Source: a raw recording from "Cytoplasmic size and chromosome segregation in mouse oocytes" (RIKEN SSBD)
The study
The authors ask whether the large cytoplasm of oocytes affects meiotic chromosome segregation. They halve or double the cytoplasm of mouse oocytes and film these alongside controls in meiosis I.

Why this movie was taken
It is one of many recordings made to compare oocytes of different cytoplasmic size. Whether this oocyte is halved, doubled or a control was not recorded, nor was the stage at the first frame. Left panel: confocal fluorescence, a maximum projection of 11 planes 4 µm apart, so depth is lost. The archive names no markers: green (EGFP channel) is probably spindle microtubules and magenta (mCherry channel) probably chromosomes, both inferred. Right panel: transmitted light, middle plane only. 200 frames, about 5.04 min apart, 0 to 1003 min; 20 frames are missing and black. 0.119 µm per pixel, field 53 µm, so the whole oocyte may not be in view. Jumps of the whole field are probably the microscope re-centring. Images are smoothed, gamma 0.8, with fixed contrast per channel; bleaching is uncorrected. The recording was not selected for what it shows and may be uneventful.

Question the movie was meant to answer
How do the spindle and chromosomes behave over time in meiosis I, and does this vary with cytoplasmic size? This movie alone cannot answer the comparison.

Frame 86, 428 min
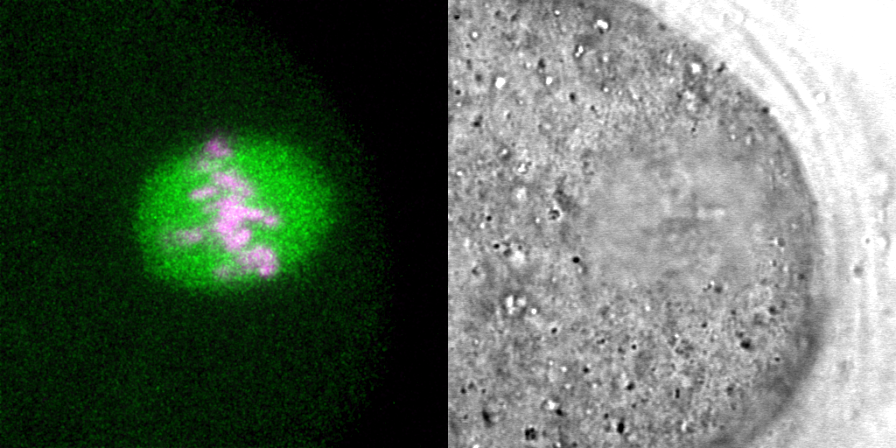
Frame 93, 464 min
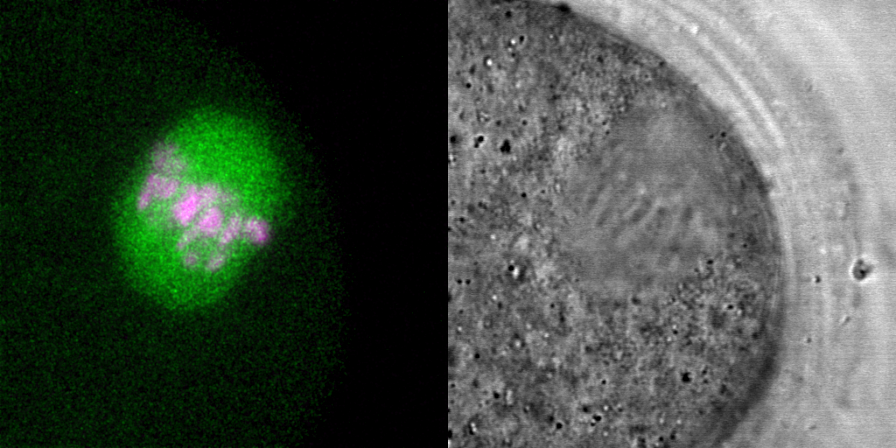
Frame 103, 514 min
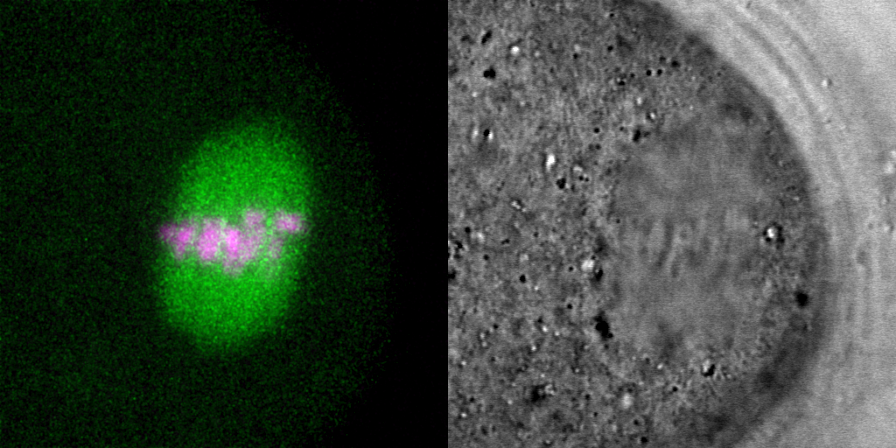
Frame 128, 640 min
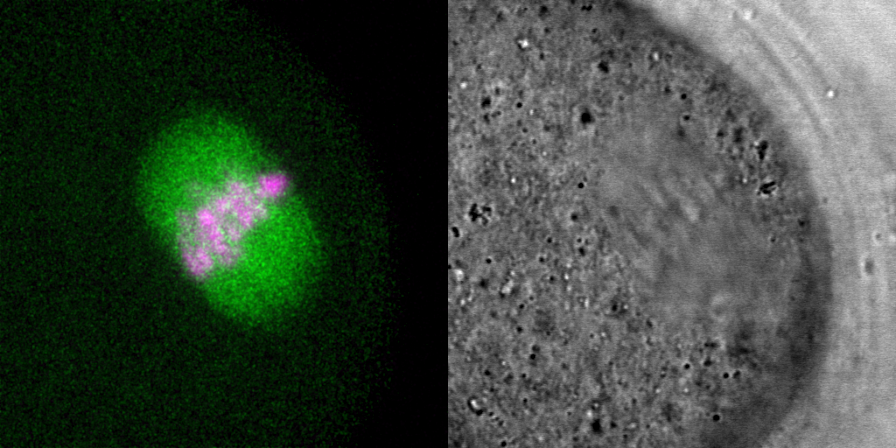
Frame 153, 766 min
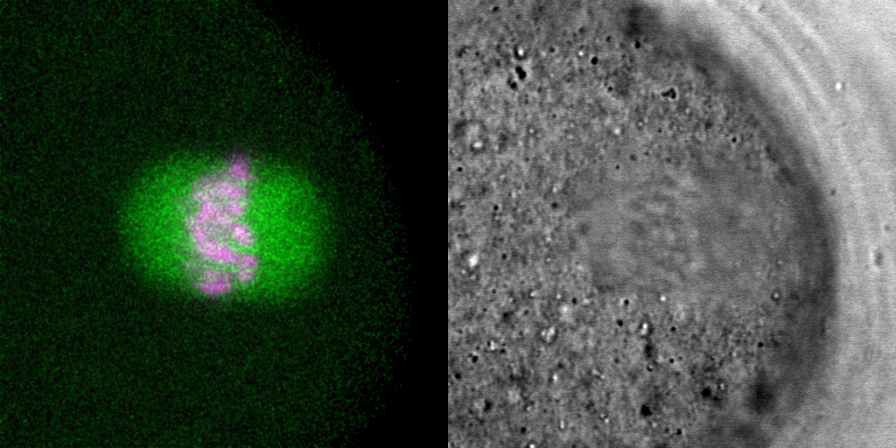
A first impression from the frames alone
Successive spindle turns add up to one slow rotation of roughly 220° in a single sense, about a nearly fixed centre. Seen: the notes treat the turns as separate swings, but on the sheets they share one direction. By eye, the plate runs steeply from upper left to lower right at 428 min, is near level at 514-544, rises to the right at 600-640, is upright at 766-827, leans to the upper left at 857-932 and has turned further by 1003. A compact bivalent at one plate end goes from the cortex-facing side (600) through oblique (640) to the top (685-827) and then upper left (857), supporting the same sense through the first half of the turn. Inference: rolling of the whole oocyte in the image plane should carry this off-centre spindle around the cell centre, yet the nearest cortex stays on the same side throughout. Rolling about other axes should foreshorten the spindle, which stays about 25-28 µm long. The spindle itself therefore probably pivots within the cytoplasm, which the notes left unresolved. Asymmetric actin flow or unequal pole forces could exert such a persistent torque. The motion is stepwise, and before about 400 min it went both ways.

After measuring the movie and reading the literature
Stalled egg spindle turns in place, one way
In one of four mouse egg cells filmed, whose first division stalled, the chromosome-separating spindle turned about 250 degrees in one direction over ten hours, almost on the spot, while the coat around the cell did not turn; what drove it is unknown.

Two limits come first. This is one oocyte of four, and the three others do not repeat it. The test the mechanism needs, movement of the cytoplasm next to the spindle, cannot be run: granules lose all match between frames five minutes apart, although the same measurement detects zona, spindle and a synthetic turn. Actin was not imaged.

What is seen is solid. A mouse oocyte normally moves its first meiotic spindle to the cell edge and divides. Here no division occurs by 1003 min, and the spindle centre stays about 14-21 µm from the cortex. Between ~408 and 1003 min the spindle turns 254° counter-clockwise and the separately segmented plate 245°. The largest reversal is 13.5°, no step exceeds 25°, and a compact bivalent keeps its place at one end of the plate through most of the turn. A null that allows for picking the best stretch gives such a one-way run in under 1% of shuffles. Against that, the total range is only borderline unusual, the earlier drift was 85° the other way, and half-hourly steps show no steady positive correlation.

Could the projection, or rolling of the cell, produce it? Projection alone cannot make a plate and landmark travel through 250°, but it hides tilt. The spindle looks shortest when it points along the bearing to the cortex, as expected if it turns in a plane tilted from the image, and a thick spindle tilted 40° would shorten only this much. Foreshortening therefore cannot exclude the cell rolling about a tilted axis. Surface texture helps: the zona turned 6° while the spindle turned 174° in the same 83 frame pairs, and limb cytoplasm 12° against 149°, though the latter is noisy and open to fixed shading. Rolling with the zona is excluded; rolling inside the zona is unlikely but remains.

A persistent torque is inference. In windows with a formed spindle, the others show one-way runs of only 41-44°, against 167° and 103° in two windows here. The one comparable long metaphase, L10, does not accumulate, which speaks against a general property of stalled spindles. Slow wandering of an unanchored spindle, or carriage by a local vortex, remains as good an account.

The record's abstract does not mention turning, and the paper was not openly available. The nearest paper opened reports anaphase II rotation and drug-induced spinning round the periphery; a meiosis I migration model includes rotation. What may be new is a single long turn in place in metaphase I. Raw 3D stacks, faster imaging and a count over all stalled oocytes would decide.

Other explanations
1. Cell and zona rolling together: zona turns 6° against 174°. ~2%. 
2. Cell rolling inside its zona. About the image normal: would carry the spindle round the cell; bearing has no trend. About an axis through cell centre and spindle, tilted towards the viewer because of an unknown depth offset: I first dismissed this on foreshortening, wrongly. A 26 x 16.7 µm ellipsoid tilted 40° still projects to 22.6 µm, and length is indeed shortest along the bearing. Only the limb texture (12° against 149°, noisy) speaks against it. ~12%. 
3. Re-centring, splice or axis-unwrapping artefact: translations cannot turn the spindle against the zona; steps ≤25° and a landmark persists. ~1%. 
4. Local vortex carrying the spindle: not excluded. Far cytoplasm matches at 0.190, null 95% 0.239; the same test detects zona, spindle region and a synthetic turn. 
5. Wander with no preferred sense: independent sign flips rejected at p≤0.007, but longer persistence, selection of this movie by eye, the opposite early drift and n=1 leave it the leading account of the drive. 
6. Phototoxic or otherwise abnormal arrest as the background state: untestable here.

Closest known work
Nearest opened: PMC8448345 (passages). Mouse oocyte spindle rotation with a stochastic trigger, but in anaphase II, ~50° in controls; with Bi-2536, 10/35 spindles 'engaged in a spin around the cell periphery', orbiting rather than turning in place. What is left as new is a single case of a metaphase I spindle turning more than half a circle in place. 
PMC6959240 (passages): MI migration model that already includes rotation and torque from actin and mitochondria; no long one-way turn in the passages. 
PMC3128265 (passages): Spire1/2 depletion slows MI spindle translation; no rotation found. 
PMC7125192 (passages): MI spindle motion and cortical tension; no rotation found. 
PMC6168559 (passages): MI spindle orientation and 90° rotation after anaphase, as debated in the literature. 
PMC4725770 (opened; no match for 'rotat'). PMC3587830 not in the open collection. Searches 14, 17-19, 25, 26, 30: nothing closer in titles or openings.

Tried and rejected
Foreshortening as proof against whole-cell rolling: rejected, since a thick spindle hides a ~40° tilt. Granule velocimetry in far cytoplasm: no frame-to-frame match late or early, though zona, spindle and a synthetic turn are detected; flow is untestable, not absent. Cytoplasmic annulus polar correlation: ~0.1, uninformative. Chromosome polar correlation: same sense but 96° against 170°. First zona/limb test on a third of the pairs: uninformative because those pairs carried almost no net turn (and a synthetic control of 3° was recovered); repeated on all 104 pairs. Focal-plane edge against projected outline: differs by ~1 µm, too small and method-dependent to fix the depth offset. Oocyte diameter from partial arcs (~68 µm, L13 63, L10 58, L15 57): not used to assign a treatment. Plate kymograph: uninformative.

